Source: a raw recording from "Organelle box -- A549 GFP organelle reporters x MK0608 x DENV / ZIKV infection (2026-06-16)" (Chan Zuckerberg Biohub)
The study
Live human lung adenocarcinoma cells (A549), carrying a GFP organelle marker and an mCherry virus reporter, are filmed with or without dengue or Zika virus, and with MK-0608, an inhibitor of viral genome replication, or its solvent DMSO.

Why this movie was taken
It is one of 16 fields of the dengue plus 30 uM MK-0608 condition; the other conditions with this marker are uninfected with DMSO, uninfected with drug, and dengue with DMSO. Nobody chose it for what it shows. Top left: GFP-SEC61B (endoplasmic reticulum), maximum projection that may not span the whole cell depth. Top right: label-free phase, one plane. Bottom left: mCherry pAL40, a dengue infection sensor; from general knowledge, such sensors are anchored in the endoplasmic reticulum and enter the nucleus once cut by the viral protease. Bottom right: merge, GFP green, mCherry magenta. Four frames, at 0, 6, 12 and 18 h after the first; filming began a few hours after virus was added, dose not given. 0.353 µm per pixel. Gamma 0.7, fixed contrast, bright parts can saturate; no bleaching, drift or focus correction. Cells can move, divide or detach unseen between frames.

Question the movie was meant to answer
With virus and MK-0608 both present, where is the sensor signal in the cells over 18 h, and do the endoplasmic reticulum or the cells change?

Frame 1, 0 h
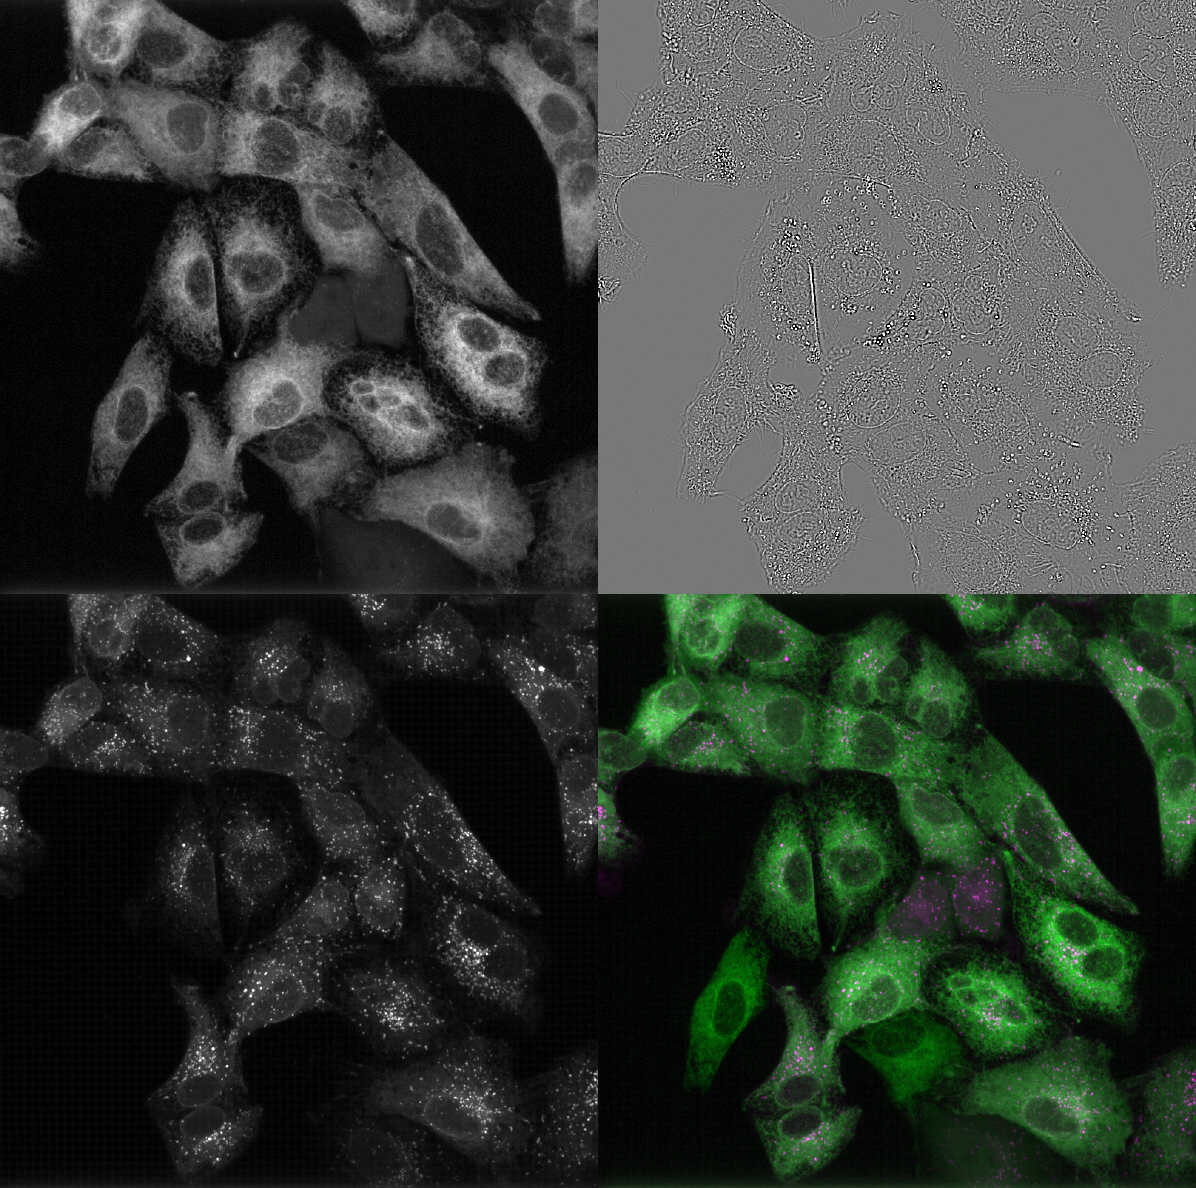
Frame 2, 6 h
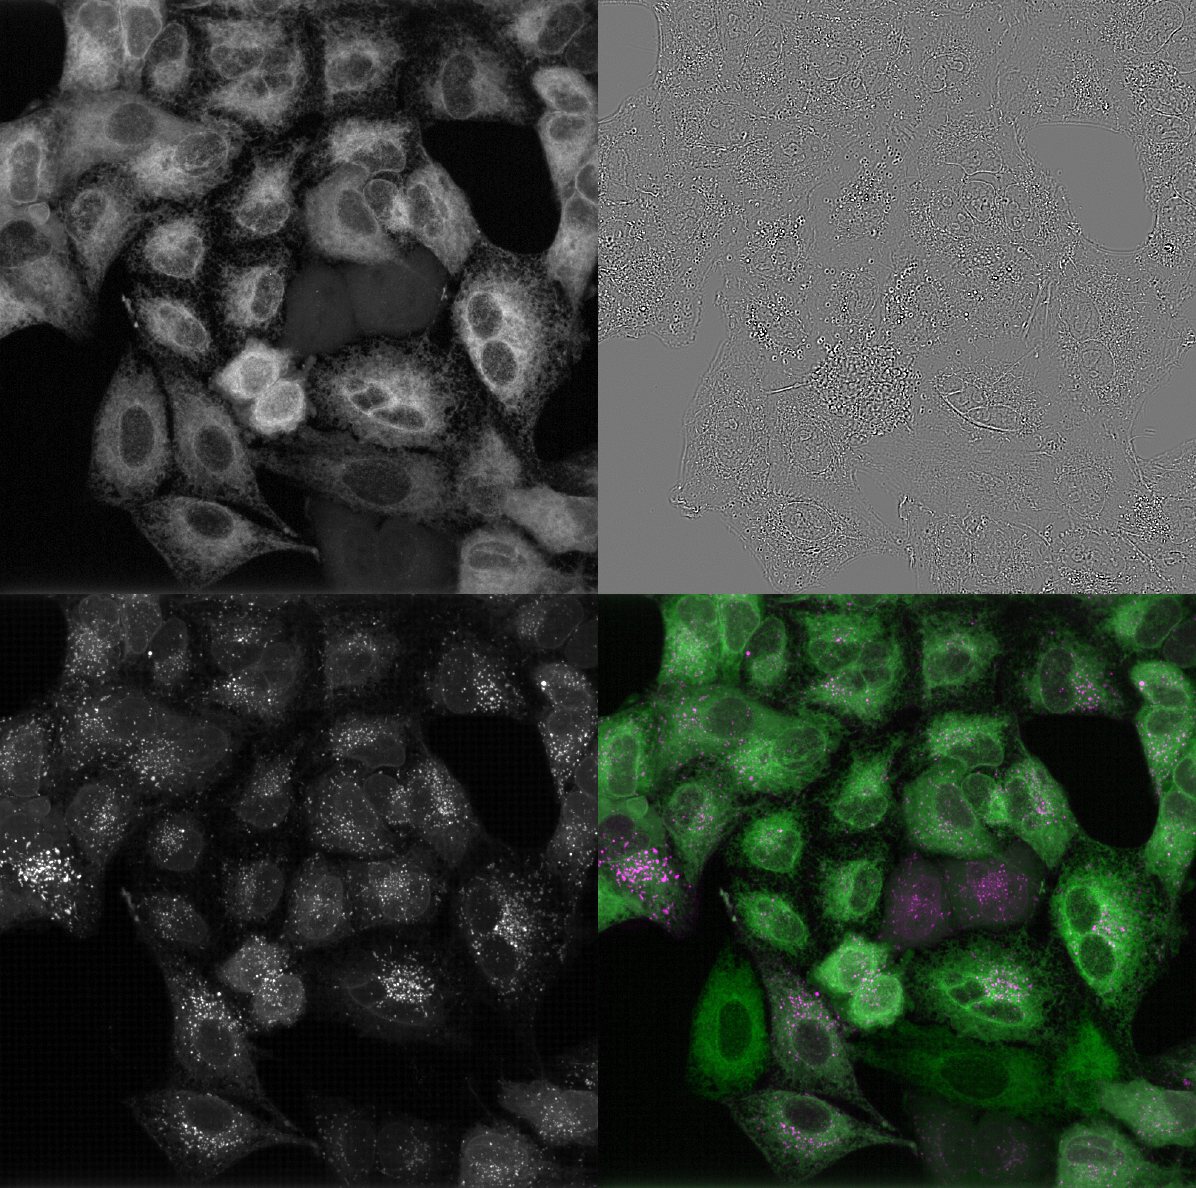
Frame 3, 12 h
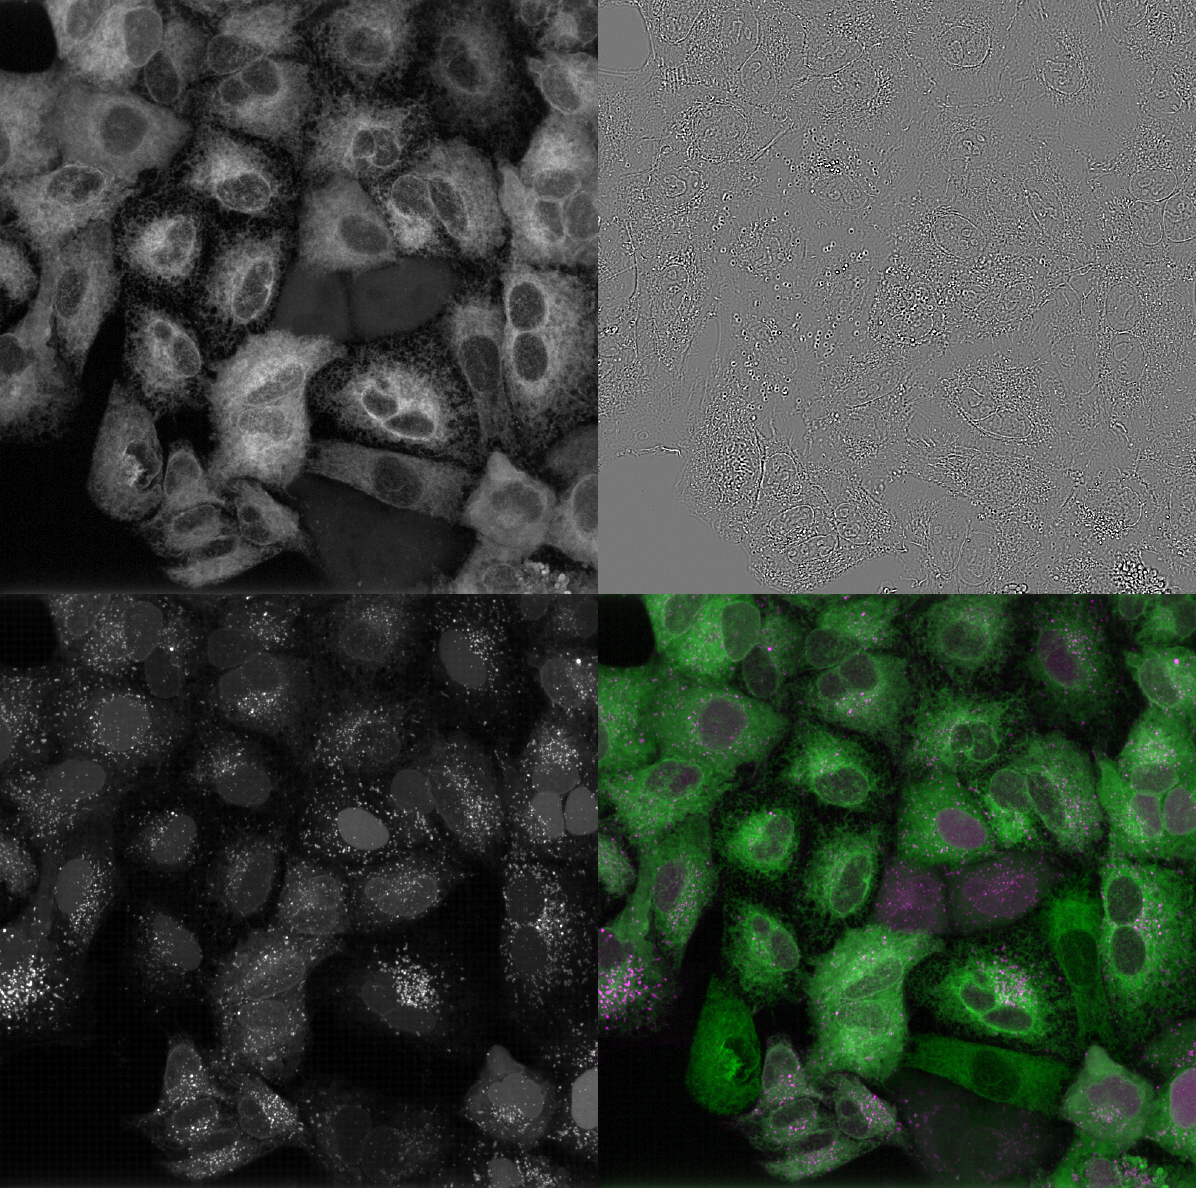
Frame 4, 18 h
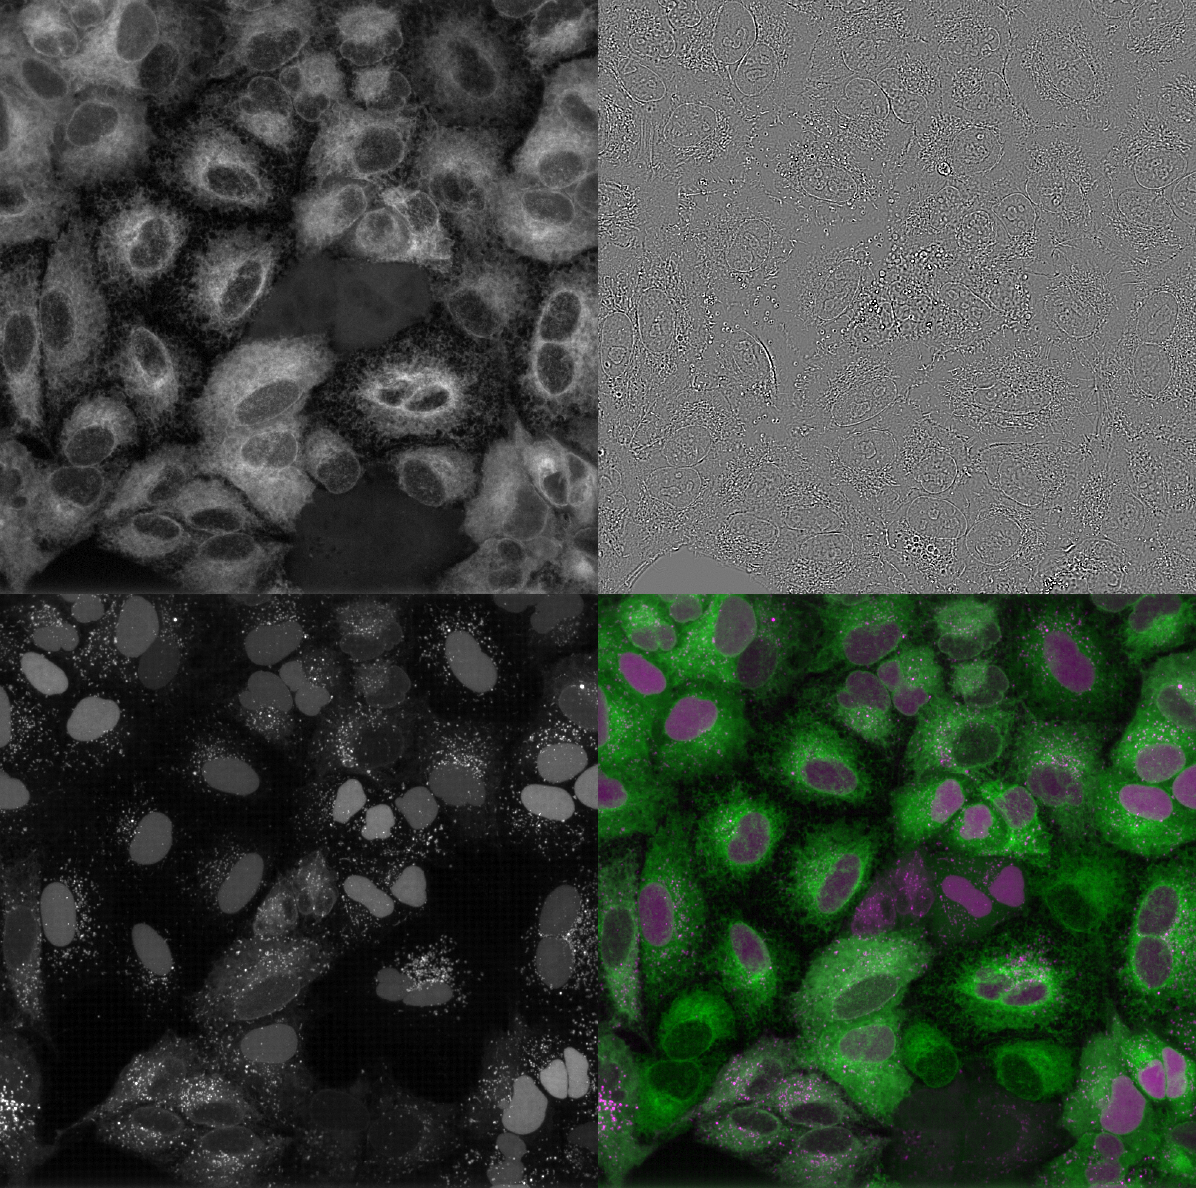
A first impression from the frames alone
Protease sensing comes apart from gross ER remodelling under MK-0608. Seen: by 18 h most sensor-positive nuclei are filled, yet SEC61B in nearly all of these cells still forms a lacy network with a smooth nuclear rim. The notes record dense perinuclear ER masses in dengue fields with DMSO, including in nuclei of similar brightness. Inference: a small, cumulative protease dose may be enough to cut the sensor, while ER clustering needs more viral protein, active RNA synthesis or more time. The drug may hold cells in a state of viral translation without a visible replication compartment. Lag alone could also explain it, because conversion is about 6 h late and the ER change may simply follow later.

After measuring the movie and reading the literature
Drug separates dengue protease signal from ER clumping
With a drug meant to block dengue genome copying, only 3 of 45 cell nuclei filled with the virus-protease sensor at 18 h scored as having dense membrane beside them, against 34 of 36 filled nuclei in untreated infected cells at 12 h, although a slower course in treated cells is not ruled out.

Not tested: viral protein, viral RNA and times after 18 h. The cause below is therefore inference.

Dengue normally gathers the endoplasmic reticulum (ER) into a dense clump beside the nucleus. In this experiment a sensor moves into the nucleus once the viral protease cuts it. The first reader said that, under MK-0608, cutting occurs without the clump. In the two drug fields opened, the pixels agree.

In dengue with DMSO, nuclei begin to fill by 6 h, and by 12 h filled nuclei have bright SEC61B masses beside them. With drug, faint filling appears at 12 h and many nuclei are filled at 18 h, yet the ER remains a network with smooth nuclear rims. Dense perinuclear ER scored in 3 of 45 filled drug nuclei at 18 h, against 34 of 36 in DMSO at 12 h and 41 of 52 at 18 h. A second ring measure gives 7 of 45 in drug, at least one of them a bright neighbour. Dense-ER area at 18 h was 8.8 and 9.0% with DMSO, 1.2 and 0.2% with drug, and 1.4 to 1.7% in uninfected fields.

Delay is the main objection. Matched for nuclear brightness, the ER index was 1.81 with drug (26 nuclei) and 3.45 with DMSO (21). Matched for nucleus/cytoplasm ratio 6-14, about 1 of 16 drug cells and 35 of 44 DMSO cells were dense. These speak against delay alone. But most drug cells were less converted: at 18 h their nucleus/surround ratio resembled DMSO at 6 h, when few masses are obvious, and at the part-filled stage DMSO cells were already ahead. Six followed drug cells gained no mass in 6 h, but only about four of seven DMSO cells clearly had one. The brightest drug nuclei sit beside a small patch. A slower course remains possible.

My preferred explanation is a dose threshold: limited translation cuts an accumulating sensor but supplies too little nonstructural protein to cluster the ER. Published work shows that NS1-4B alone clusters ER, and vesicle packets form from replication-independent polyprotein.

No paper accompanies the data. The nearest study I opened reports sensor translocation and ER intensity rising together in dengue. JNJ-A07 is known to block vesicle packets while sparing polyprotein cleavage. What is left as new is this separation in live infected cells under a polymerase inhibitor.

Limits: one well per condition, two fields per infected arm, and a maximum projection that may miss depth. Filming to 36-48 h with NS3, NS4B and dsRNA staining would decide.

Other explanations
1. Lag: masses would appear after 18 h (about 30%). For: conversion is about 6 h late; drug cells at 18 h are, by nucleus/surround ratio, near the DMSO 6 h stage, when few masses are obvious; the brightest drug cell has a patch. Against: at ratio 6-14 about 1 of 16 drug against 35 of 44 DMSO cells are dense; 0 of 6 followed drug cells have masses, but the DMSO comparison is only about 4 of 7. Decisive test, later frames, does not exist.
2. Clustering needs active RNA synthesis rather than protein dose (about 10%). For: compartments and RNA rise together in ZIKV. Against: replication-independent polyprotein forms vesicle packets; NS1-4B clusters ER. Untested here.
3. The drug acts on host processes needed for masses (about 4%). Uninfected+drug ER resembles uninfected+DMSO in one field each; an infection-specific effect is untested.
4. Artefact (about 1% for display or focus; a well effect cannot be tested with one well per condition). Rims and network are sharp in drug fields, contrast is fixed, and sensor does not broadly fill nuclei in uninfected+drug cells.

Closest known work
Nearest: PMC9640912 (opened, passages). FlavER reporter in live cells; DENV sensor translocation correlates strongly with perinuclear ER intensity (14 infected cells). Same two readouts; the passages searched mention no replication inhibitor. Left as new: the two readouts separating in live infected cells given a nucleoside polymerase inhibitor.
PMC10754076 (opened, passages): ER concentrates into perinuclear main replication compartments, for ZIKV and also DENV; NS1-4B alone clusters ER; compartments and vRNA rise together; bortezomib and a FASN inhibitor block it. No polymerase inhibitor or protease sensor in the passages read.
PMC11271582 (opened, passages): JNJ-A07 leaves polyprotein cleavage intact but blocks vesicle-packet formation. Same principle; different drug class, EM scale, plasmid expression for this test.
PMC6508626 (opened, passages): vesicle packets form from replication-independent polyprotein.
PMC5697845 (opened, passages): NS3 protease sensor signal falls with 2'-C-methyladenosine, a related nucleoside; bulk readout, no ER.
PMC4862633 (abstract only): 7DMA (MK-0608) inhibits ZIKV replication.

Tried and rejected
Brightness mismatch: addressed by binning on nuclear sensor and on nucleus/cytoplasm ratio. Fixed lag: weakened by the ratio 6-14 bin, but not rejected, because the equal-interval groups start unequal and the followed cells are few. Drug effect on ER alone, or drug-induced sensor release: not seen in B7.
Saturation: absent in drug fields, and it would understate the DMSO masses. Projection: GFP is a maximum projection that may not span the depth, so masses outside it could be missed, and stacked cells could raise the index; both arms were processed alike, drug fields show sharp rims and network, and depth was not testable. All 4 frames were kept, so no frame excerpting; 6 h gaps prevent exact timing. Medians and 3-pixel smoothing could dilute small patches, as in the lower-right cell, but not the large masses that the same measure finds in DMSO.
Automatic nuclei in uninfected fields failed (puncta picked), so those baselines are whole-field only.

